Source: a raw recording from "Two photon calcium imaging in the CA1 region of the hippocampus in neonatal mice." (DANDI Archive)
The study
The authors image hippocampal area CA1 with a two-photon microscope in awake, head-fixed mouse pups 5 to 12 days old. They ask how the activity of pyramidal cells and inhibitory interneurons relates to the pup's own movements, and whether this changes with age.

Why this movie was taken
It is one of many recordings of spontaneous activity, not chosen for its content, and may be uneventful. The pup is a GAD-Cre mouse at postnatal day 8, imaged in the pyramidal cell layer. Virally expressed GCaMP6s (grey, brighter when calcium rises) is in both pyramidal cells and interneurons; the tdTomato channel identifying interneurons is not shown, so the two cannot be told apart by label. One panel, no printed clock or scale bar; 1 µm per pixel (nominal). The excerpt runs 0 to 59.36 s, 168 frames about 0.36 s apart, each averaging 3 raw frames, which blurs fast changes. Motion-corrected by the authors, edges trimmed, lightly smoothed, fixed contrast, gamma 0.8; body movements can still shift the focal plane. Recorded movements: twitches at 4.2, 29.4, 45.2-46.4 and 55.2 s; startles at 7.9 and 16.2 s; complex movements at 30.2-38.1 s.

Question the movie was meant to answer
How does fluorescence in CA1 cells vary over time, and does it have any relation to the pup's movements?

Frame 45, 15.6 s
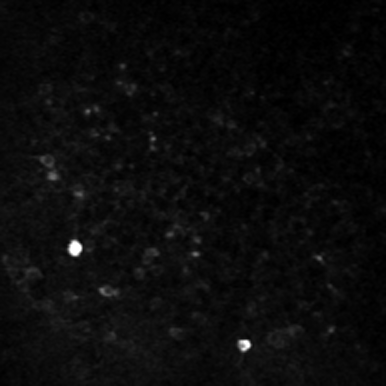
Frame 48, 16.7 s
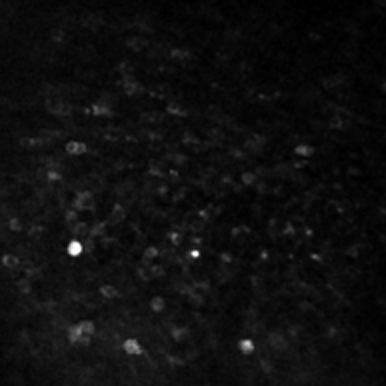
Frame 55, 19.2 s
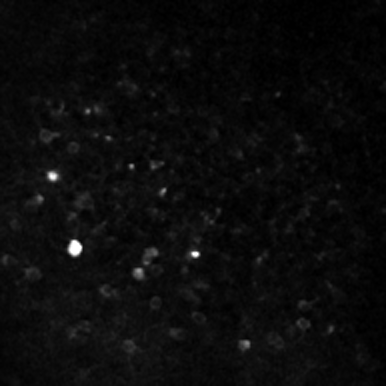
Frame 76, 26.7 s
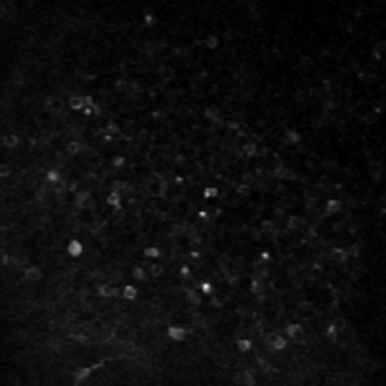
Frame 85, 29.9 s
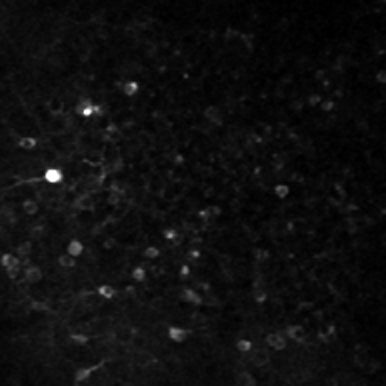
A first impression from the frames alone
One soma makes all its strong bursts in movement-free intervals. Seen: the soma strongly active at 14.6-15.6, 41.2-42.3, 50.8 and 53.3-54.4 s is at the same place each time, so these events, noted separately, belong to one cell. None of these bursts starts during or just after a recorded movement, and the cell stays at a low or falling level through the bursts near 5.7, 33.1, 46.2 and 56.2 s. Inference: it may be driven by internal or quiet-state input, or be inhibited during movement-related bursts; it is the reverse of the compact middle soma. Roughly two thirds of the excerpt lies outside movement and the two seconds after it, so four bursts could fall there by chance.

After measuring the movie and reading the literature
One cell's bursts miss movements, as chance allows
In a minute of recording from an 8-day-old mouse pup's hippocampus, all four strong bursts of one nerve cell began outside movements and the two seconds after them, but this is no more than chance would give among the cells counted, and three of the cell's nine rises did fall in those periods.

Three tests that the claim needs could not be run: the rest of the recording, the cell-type label, and the same cell in another session. The chance test could be run, and it went against the claim.

The cell is real. A compact soma near the lower edge brightened strongly from 14.6, 40.5-40.9, 50.8 and 53.3 s, with a smaller rise at 44.8 s. Each rise had the shape and position of the resting cell, and the ring around it hardly changed, so focus, neuropil or a second cell is unlikely. Saturation clips the peaks and frame averaging blurs onsets by about a frame, but neither could create the bursts. The one-minute excerpt could create the pattern, because it supplies only a handful of events.

All four strong onsets, and five of five with the small one, fall outside movements and the two seconds after them. With a tail of three or four seconds one falls inside; including one frame before movement brings in the 44.8 s rise. The cell is also not silent otherwise. Four further small rises lie on its own outline, and three of them are in the windows: after the 4.2 s twitch, and during and at the end of the complex movements. Counting all nine, three fall inside windows that cover 38% of the time.

Shifting the onsets around the minute gives P = 0.14 for the four, 0.11 for the five and 0.55 for all nine. Five of 38 somata with at least three events had none in the windows, against 5.5 expected from shifts. This cell is the only one of 13 with at least five events and none inside, but 46% of shuffles give at least one. In its favour, events in the population lean towards movement, and under an independence assumption that makes such a cell rarer, about 0.1 expected.

Cause is untested. Inhibition by movement has mixed, weak evidence: a slight fall around the 7.9 s startle and the fastest of five decays across the 45.2-46.4 s twitches speak for it, while rises around the 4.2 s twitch and after 38.1 s, and ordinary decays across the 16.2 s startle and 55.2 s twitch, speak against it.

An overlapping movie from the same pup was registered, but the cell could not be identified there.

The source paper (PMC9363116) already counts immobility-associated cells from P5 to P12 by a 99th-percentile shift test. This cell does not reach that level in this minute. I judge chance timing about 80% likely and a genuine preference about 15%; nothing new is left.

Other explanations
1. A genuine immobility-preferring cell, of the kind the paper counts. For: 5 of 5 larger onsets outside the 2 s windows in a population leaning to movement. Against: no shift test reaches 0.05, dependence on the window, 3 of 9 rises inside when small ones are counted. About 15%.
2. Inhibition of this cell by movement. For: the authors report movement-related reduction of pyramidal activity after P8-10; mean signal falls from 0.109 to 0.085 around the 7.9 s startle, with a minimum of 0.074 just below the trace's 10th percentile of 0.082; the decay spanning the 45.2-46.4 s twitches is the fastest of five (tau 1.69 s). Against: the mean rises around the 4.2 s twitch (0.083 to 0.116) and after 38.1 s (0.102 to 0.129), is flat at 29.4 s, and the other decays spanning movement (2.24 and 1.87 s) are like those without it (1.86 and 2.36 s). Slow indicator and low floor make this a weak test, not an exclusion. About 5%.
3. Activity preceding movement: leads to the next movement are 1.6, 4.7, 0.4, 4.4 and 1.9 s, not consistent. The paper notes a build-up about 1 s before movement in P12 pups. Below 5%.
4. Artefact or two overlapping cells: made unlikely for the main rises by outline match and flat ring.

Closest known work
PMC9363116 (opened): same dataset and same category, immobility-associated CA1 cells from P5 to P12. It differs in being population-level; this cell in one minute does not reach a comparable criterion, so nothing is left as new beyond a description of one cell. PMC11501041 (opened at its immobility passages): interneuron networks favour CA1 synchrony in awake immobility; not about a single pup cell. PMC10217913 (not opened, abstract opening only): neonatal rat movement feedback and early sharp waves, the movement-driven counterpart.

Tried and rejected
Needed tests that could not be run: the cell's timing in the rest of the 12,500-frame recording, its identity from tdTomato, and its repetition in another session. In rec_15974726 a local match including the target locked onto a bright object at (257, 299), with bursts at about 1.8, 18, 24, 28 and 39 s, the last just after the 38.2 s twitch; matching without the target and the affine fit put the expected place 9-10 px away, so it was not used. The trace at (248, 300) rises at 38.0-38.4 and 48.3 s but mixes neighbouring cells. My earlier draft left out the 38.0 s and 27 s rises and the 1.69 s decay; they are now counted. Event detection uses one rule for all somata; some of the 155 regions may be processes or duplicates, so population fractions are approximate. The 0.36 s frame averaging limits the 44.8 s onset relative to the 45.2 s twitch.

